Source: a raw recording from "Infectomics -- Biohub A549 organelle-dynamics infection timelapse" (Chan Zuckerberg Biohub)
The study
Live A549 human lung adenocarcinoma cells carrying fluorescent reporters were imaged in 3D over time by light-sheet fluorescence and label-free microscopy, either uninfected or infected with dengue or Zika virus (MOI 5).

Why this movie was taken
It is one of 81 fields from the uninfected control well B2 (no virus or vehicle added), for comparison with dengue (B3) and Zika (B4) wells. The field was not chosen for what it shows and may be uneventful. Left panel: fluorescence, green = CAAX-mScarlet (plasma membrane), magenta = H2B-IFP (nucleus). Right panel: label-free phase of the same field, one plane. 11 frames, 120 min apart, from 5 h to 25 h after the other wells were infected (taking the archive's 'hours post perturbation' as the first frame). Scale 0.260 µm per pixel. The fluorescence is a projection that may not span the cells' whole depth, so the panels need not show the same depth; gamma is 0.7, contrast is fixed and the brightest parts can saturate. No bleaching, drift or focus correction was added. Fields of one well can overlap and are not independent replicates.

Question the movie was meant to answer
How do the shape, position, number and membrane and nuclear appearance of uninfected A549 cells change, if at all, over these 20 h?

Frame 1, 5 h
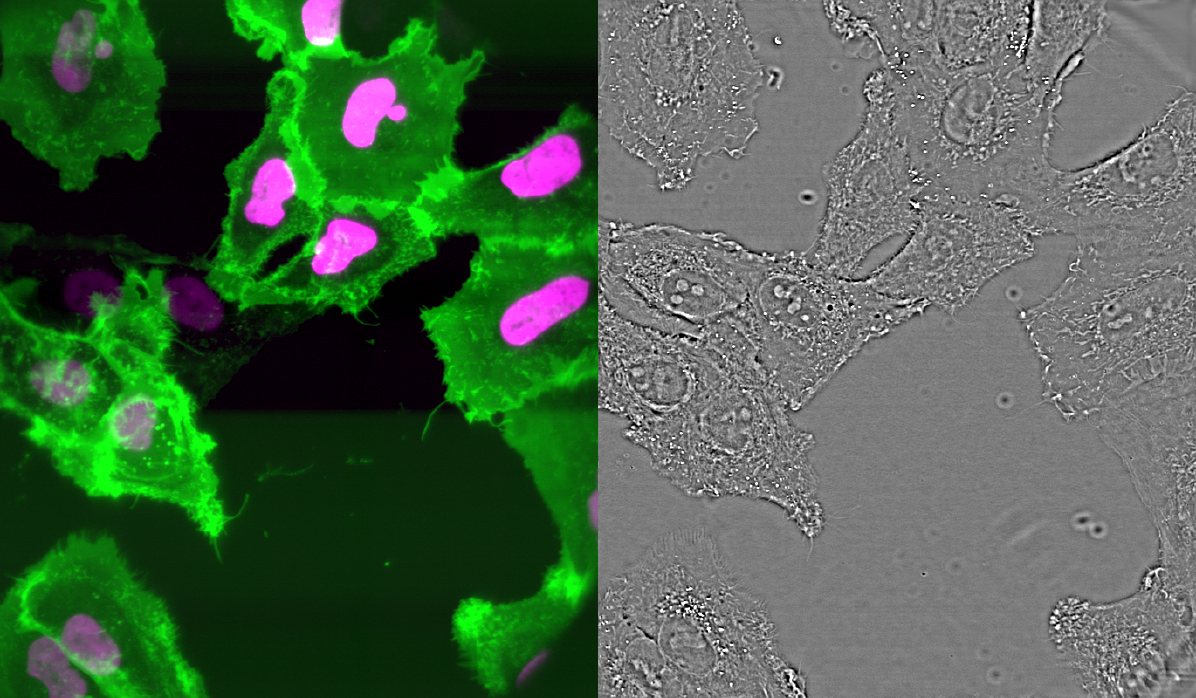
These are A549 cells, an epithelial line from a human lung adenocarcinoma, growing as a sparse, incomplete sheet. CAAX-mScarlet is anchored in the plasma membrane by a lipid tail, so it outlines cell edges, protrusions and folds. H2B-IFP is built into nucleosomes and reports chromatin. In culture, A549 cells typically crawl by actin-driven protrusion, keep loose contacts and divide about once a day. This uninfected well shows how much they move, divide or die without virus, the baseline for judging dengue and Zika effects.

At 5 h the cells look healthy and well attached: they are spread flat, with open substrate between clusters. Short spikes, probably filopodia and retraction fibres, fringe their free edges, and membrane signal is stronger where neighbours meet or overlap. Two neighbours in the central cluster still leave a slit between them. Every clearly visible nucleus is in interphase, and label-free phase shows nucleoli in several and granules in the cytoplasm.

One nucleus carries a rounded chromatin bud, and another cell has a small separate chromatin body, probably a micronucleus; both fit the chromosomal instability common in tumour lines. Two cells at the left barely express either reporter yet look intact in phase, so dimness here reflects uneven expression, not damage.

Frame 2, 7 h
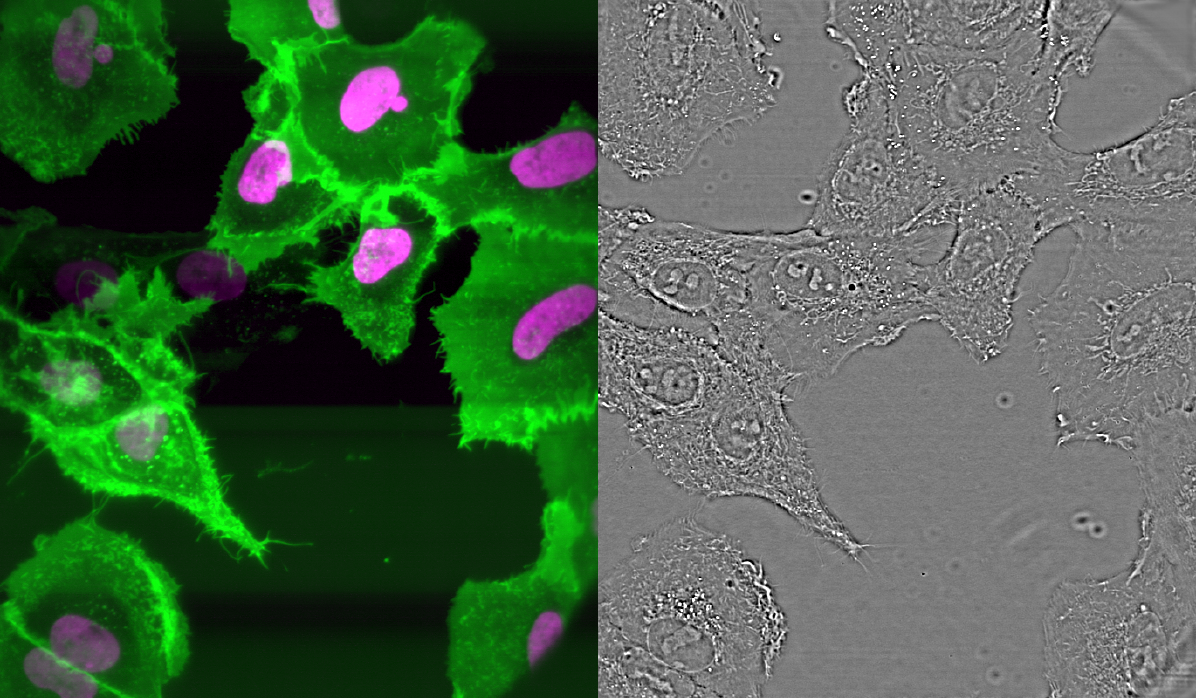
The cells are crawling and remodelling their contacts without dividing. The lower cell of the central cluster has turned and pushed a ruffled lobe into open substrate, carrying its nucleus with it. Its slit-like gap with the left neighbour has widened, yet membrane-rich contacts still hold it to the cells above. Fine processes now bridge its side, probably retraction fibres or filopodia. Phase shows the dim neighbour occupying part of that gap, so the cluster is rearranging more than breaking apart.

Elsewhere, the lower-right cell has flattened its compact, membrane-rich edge into a broad sheet, and one left-hand cell has drawn out a longer, spike-tipped process. The lower-left cell has folded up its free margin, probably ruffling or partly retracting. Such uncoordinated changes fit local cycles of actin protrusion, adhesion and contraction.

Nuclei rotate and bend as the cells move, but all clearly visible ones remain in interphase. The chromatin bud and probable micronucleus persist, so neither was a passing deformation.

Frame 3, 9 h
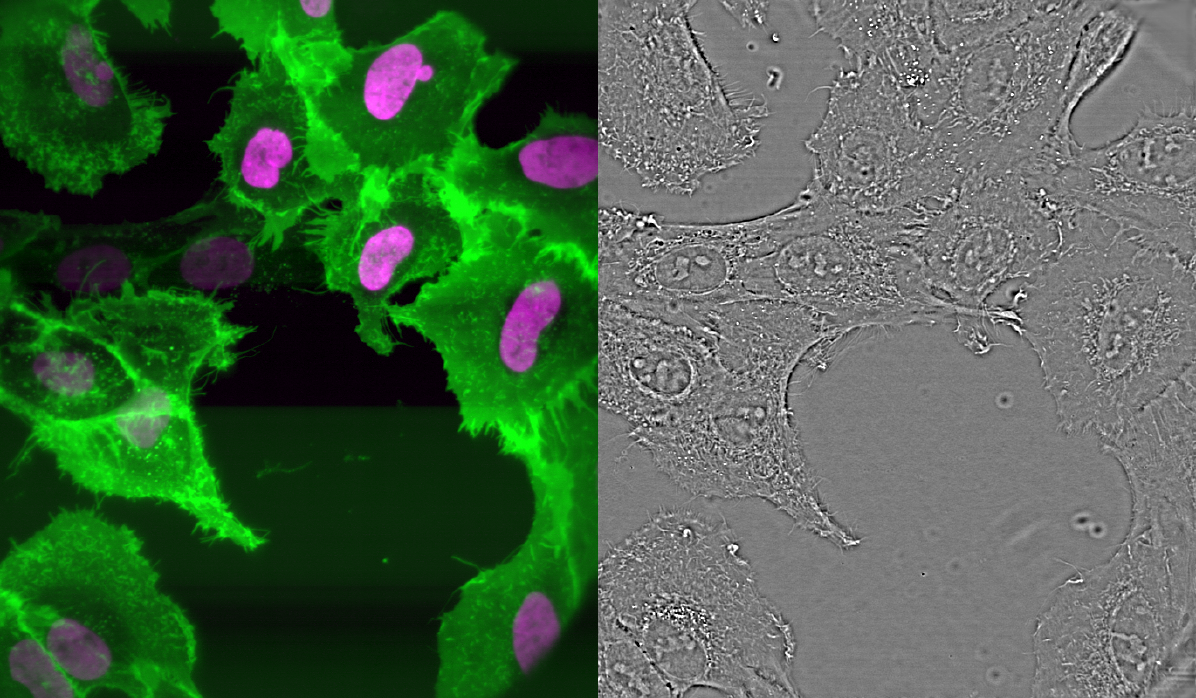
The central cluster is closing up, mainly because neighbouring cells move toward it. The lower central cell has abandoned most of the lobe it had pushed into open substrate: the lobe has shrunk to a narrow tail while its nucleus stayed nearly in place and the cell body broadened. That exploratory protrusion was therefore not sustained, probably because its adhesions released and actomyosin pulled it back. Its right-hand neighbour has meanwhile advanced with its nucleus, and a pointed front now meets that tail, leaving a small gap above.

Phase shows the dim cell's free margin pulled into a smooth concave arc, suggesting contractile tension between anchored ends. Comb-like processes still lie over this cell, probably retraction fibres or filopodia.

The lower-left cell has smoothed out its folded margin, so the earlier fold was reversible ruffling or retraction. All clearly visible nuclei remain in interphase. One now shows a deeper cleft, and the chromatin bud persists. The probable micronucleus of the upper-left cell also persists, now lying over or under the edge of its nucleus in projection.

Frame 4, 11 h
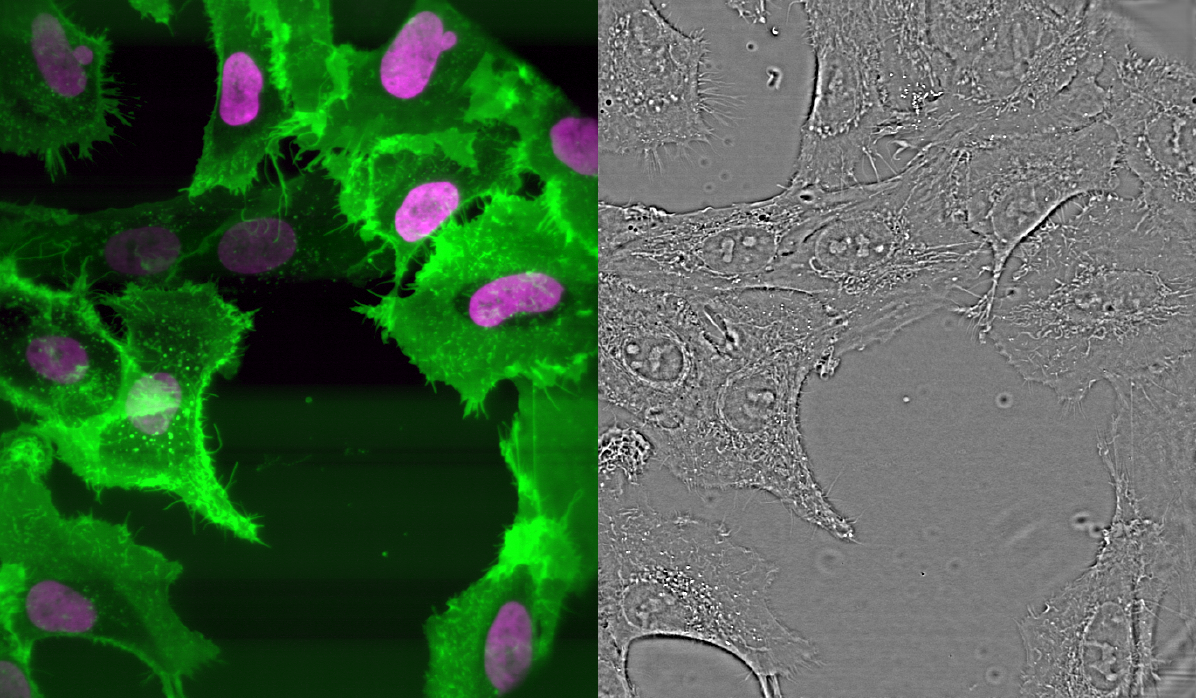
The central cluster is shearing as its cells crawl in different directions. The upper-left cell has moved away and elongated, leaving long, branched processes over the dim cell. Their position behind its retreat makes them probably retraction fibres. Its deeply cleft nucleus is now smooth and elongated, so the cleft was reversible bending, unlike the chromatin bud on the large upper cell, which persists.

The lower central cell has shifted away from the open substrate and thinned its tail, while its right-hand neighbour has advanced and turned its nucleus about a quarter-turn. Phase shows the dim cell advancing too, its lamella filling in much of the concave arc; retraction fits this less well than renewed protrusion.

At the lower left, two adjacent cells have pulled apart, leaving a smooth arched margin that suggests tension. A rounded, granular body above them has no visible chromatin, so mitosis, death and a detached fragment remain unresolved. All clearly visible nuclei remain in interphase.

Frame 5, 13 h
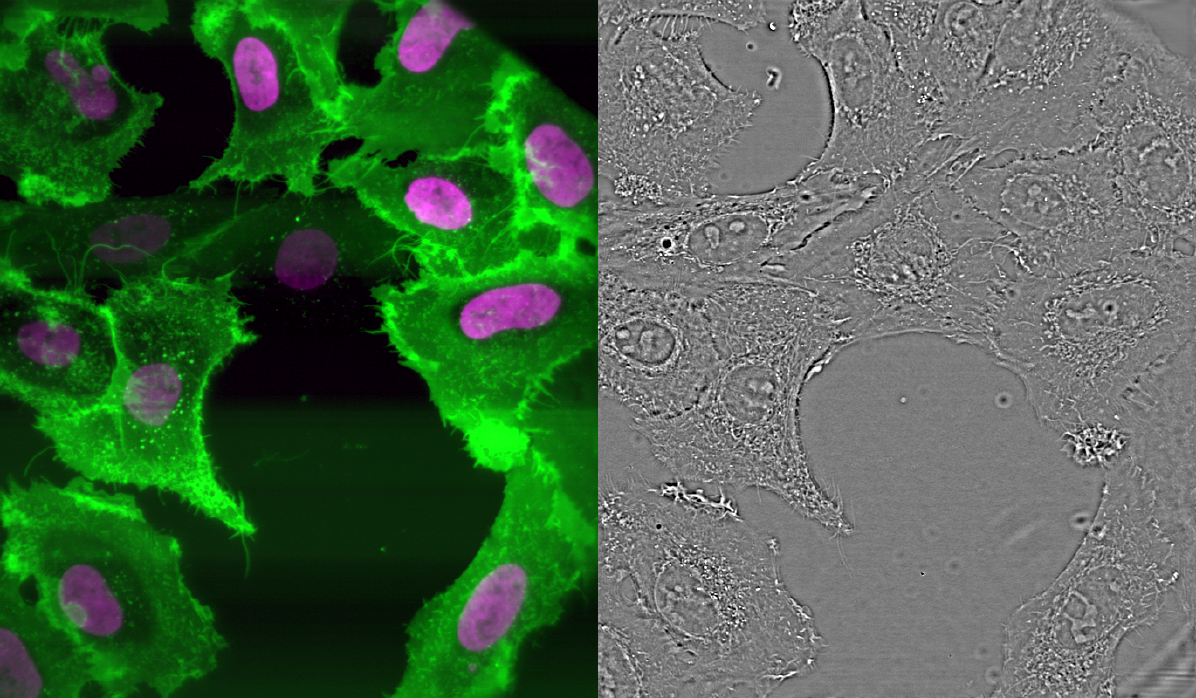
The dim cell is now bridging the central gap. Its nucleus has shifted toward the right-hand cells and rounded up, and phase shows its lamella joining the cells on both sides along a smooth concave margin, probably a contractile edge held between adhesions. This supports the earlier reading of protrusion over retraction. The lower central cell has withdrawn its tail, leaving curled processes over the dim cell, probably retraction fibres, while broadening its contact with its right-hand neighbour.

That neighbour and the lower-right cell now meet at a crumpled, membrane-rich knot without visible chromatin, probably ruffled or retracting membrane. The similar granular body at lower left has gone without visible daughters nearby, which makes mitosis less likely, though death or detachment remains possible. The lower-left cell has spread and lost its arched margin.

The upper-left corner cell's nucleus is now distinctly lobed, but all clearly visible nuclei remain in interphase.

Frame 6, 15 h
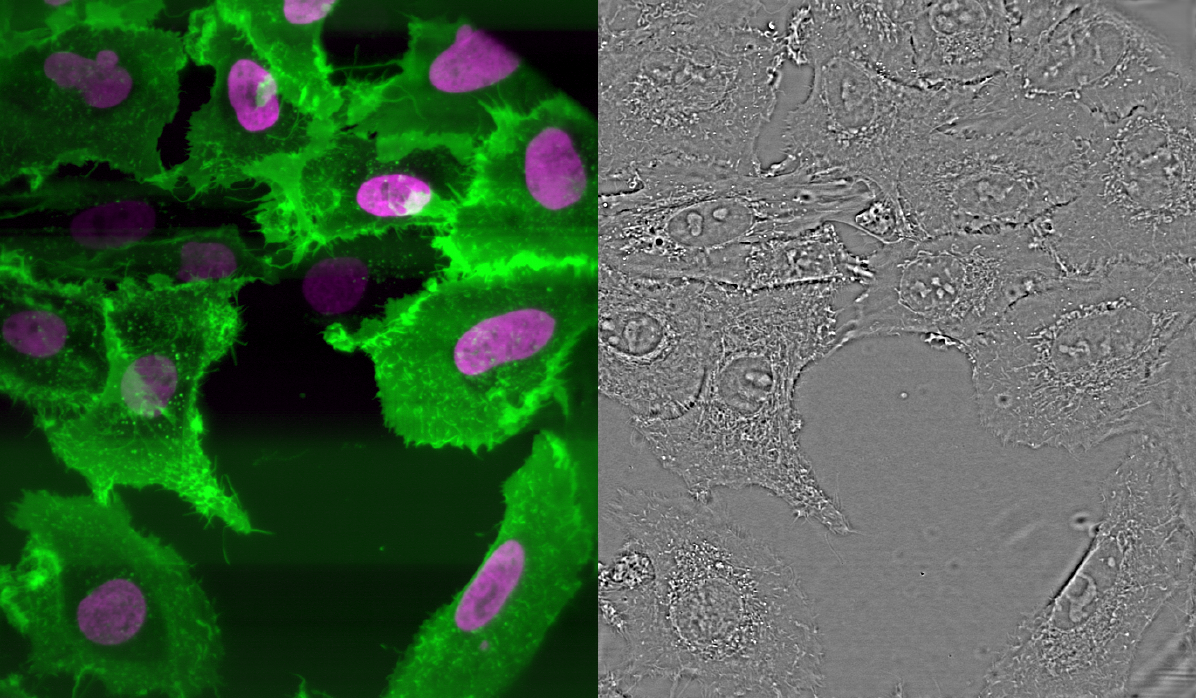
A third faintly labelled cell has appeared among the dim cells, more probably by sliding in than by division. Its small nucleus, about 140 µm², lies to the left of the bridging cell's nucleus, in a compact, sharply bordered body in phase. Division should replace one large nucleus with two smaller ones of similar chromatin content. Instead both original dim nuclei kept their size, the bridging one at about 210 µm², and neither lost anything near half its H2B. The right-hand nucleus shows several small nucleoli, but it was not replaced by a matched pair. Where the newcomer came from was not caught between frames.

The sheet is also closing above: the upper-left corner cell has spread toward its neighbour, leaving only a slit, while the cell above the dim one has pushed a lobe leftward and stretched its nucleus.

At the right, the membrane-rich knot has resolved as its two cells separated, supporting ruffled or retracting membrane. The upper of the two now has a smoother, rounded lamella; the lower has narrowed along with its nucleus. Another granular body without visible chromatin, nature unresolved, has appeared at lower left.

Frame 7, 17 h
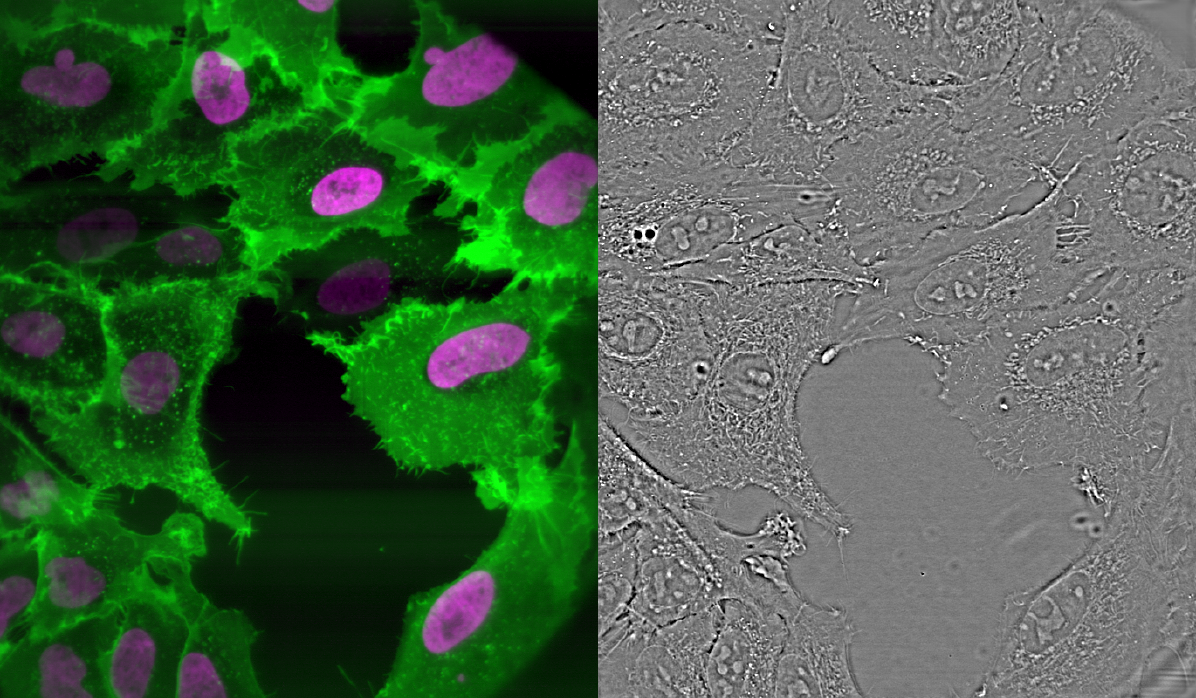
A group of cells has moved in from the lower-left edge of the field, now an important source of closure. About six small interphase nuclei occupy ground held at 15 h by one broad cell with one larger nucleus. One cell cannot yield six in 2 h, and neighbours kept their places, so immigration from outside explains this far better than proliferation or a stage shift. The original cell can no longer be identified; it may have been displaced, compressed or overrun. Membrane-rich, crumpled protrusions tip the group's front, and only a small gap separates it from the left-hand cell with the spike-tipped process.

The large right-hand cell has spread into open substrate and regained contact with its lower neighbour, while the upper-left slit has closed.

The small dim nucleus that appeared at 15 h has moved farther from the bridging cell's nucleus, to about 45 µm. The two remain unequal in size and H2B. Since daughters normally share chromatin evenly, they are probably unrelated cells.

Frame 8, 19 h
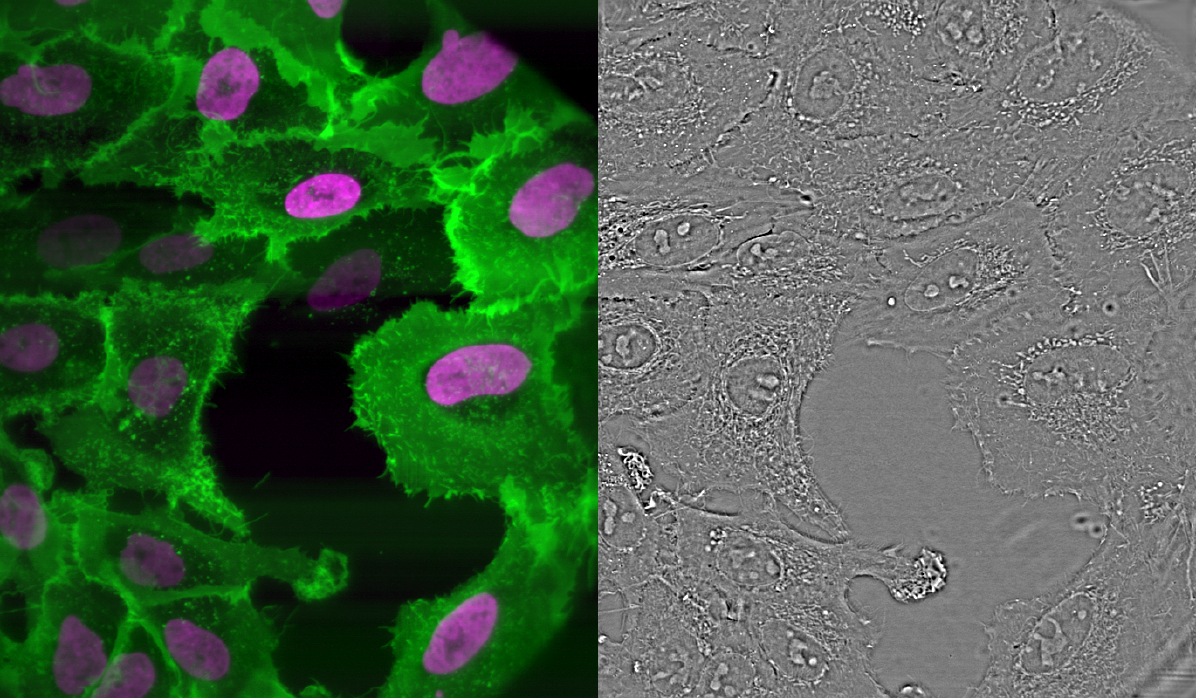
The immigrant group keeps pushing in, now led by one cell. It has extended a narrow arm about 30 µm into the remaining gap, tipped by a crumpled, CAAX-rich ruffle that is granular in phase, and what is probably its nucleus has followed. It has also nearly closed the slit beneath the spike-tipped left-hand cell. The bulbous tip could instead be an attached fragment, but its continuity with the arm favours protrusion. Five group nuclei remain clear; the sixth has probably left the field or become hidden.

On the right, the upper cell has spread a broad, spiky margin toward and probably over the dim bridging cell. Its lower neighbour has meanwhile withdrawn its pointed corner and rounded its edge, leaving more open space beneath the dim cell. Closure is therefore uneven, not a coordinated front.

The chromatin bud on the upper-right nucleus protrudes less, possibly through rotation or folding. At the upper left, the probable micronucleus still sits against its lobed nucleus. The two dim nuclei remain unequal, as expected of unrelated cells, and no mitotic figure is visible.

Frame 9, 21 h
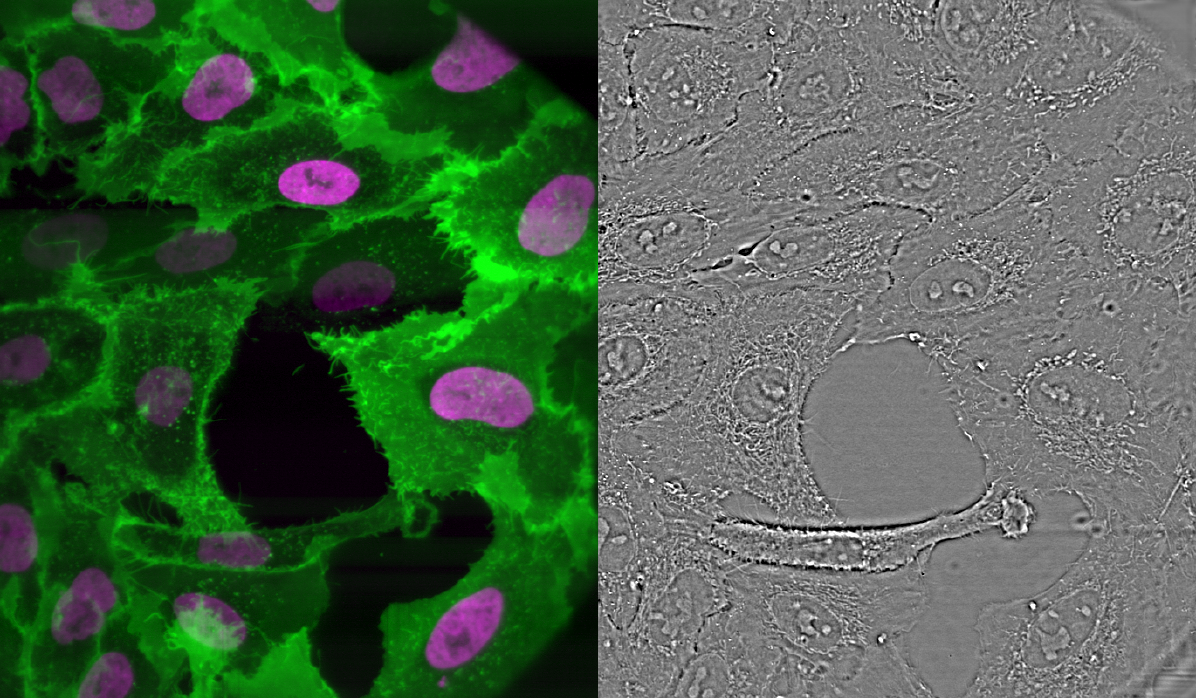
The leading immigrant cell now spans the gap and has split the open substrate into two holes. Its ruffled tip has advanced about 25 µm to the far bank, and its nucleus has followed by about 22 µm. The tip travelled with the arm, which favours a protrusion over the attached fragment considered earlier. The body has narrowed into a spindle with strong edges in phase, so it is probably thicker and under tension between its ends. Below it, a strongly CAAX-labelled cell has pushed lobes in from the lower edge, partly over an immigrant's nucleus.

The large right-hand cell has reversed its retraction, pushing a pointed, spiky corner up to the dim bridging cell. Membrane ruffles now crowd this contact, and the upper hole is fully enclosed by cells.

At the upper left, one cell may have divided. A new CAAX-rich border crosses ground that one cell held at 19 h, with nuclei of similar H2B brightness on either side, and the micronucleus is visible beside neither. But no mitotic figure was caught and one nucleus is cut by the field edge, so a shift of the original cell plus an arrival remains possible. A third nucleus at the top edge probably entered from outside.

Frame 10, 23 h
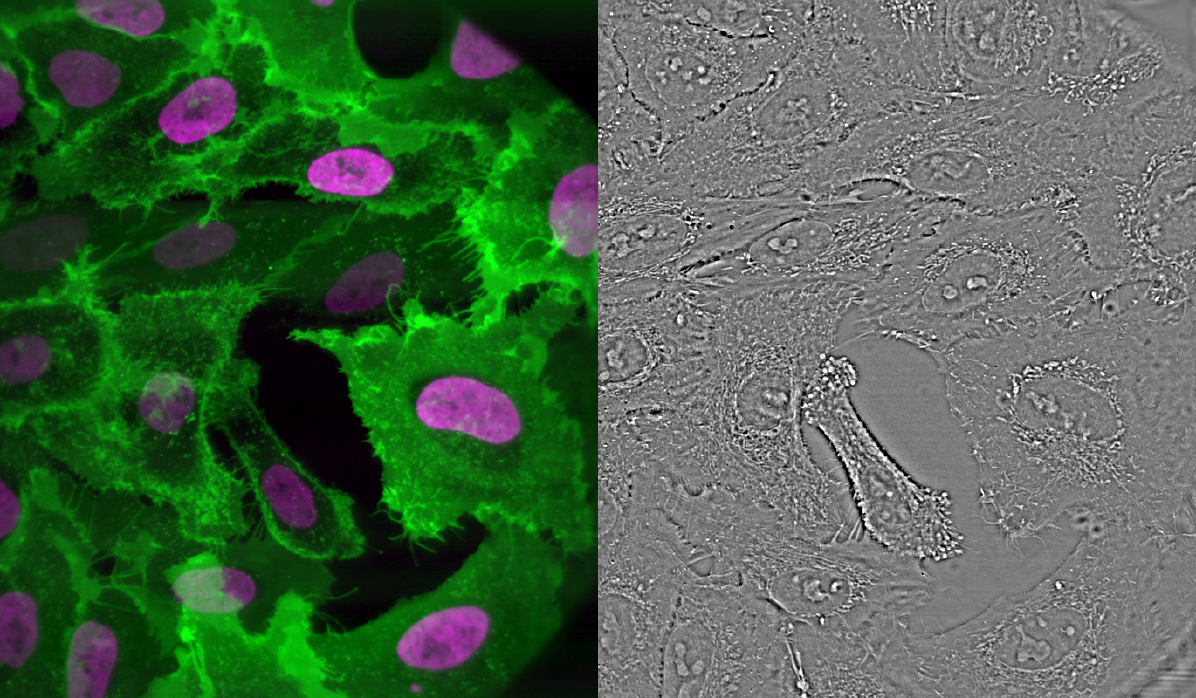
The leading immigrant cell has let go of the far bank and swung round, undoing its bridge, so the two holes have merged again. It now lies diagonally against the spike-tipped left-hand cell, about 20 µm shorter, with its nucleus displaced about 20 µm. Its strong phase edges and faint CAAX suggest that it is the same cell. Probably an end adhesion failed under tension, letting actomyosin shorten the body before it re-attached. Both ends are now granular and ruffled in phase, so which one leads is unclear. The strongly labelled cell from the lower edge has meanwhile pushed its lobes farther over the immigrants, covering most of one nucleus in projection.

The right-hand cells are also remodelling contacts. The upper one has pulled back with its nucleus, leaving long processes, probably retraction fibres, and a small gap has opened at its junction with the cell below. That lower cell keeps its corner on the dim bridging cell; its membrane-rich overlap with the cell beneath has thinned, but their edges still meet.

A small chromatin body moves with the lowest right-hand nucleus, probably a micronucleus. All clearly visible nuclei remain in interphase.

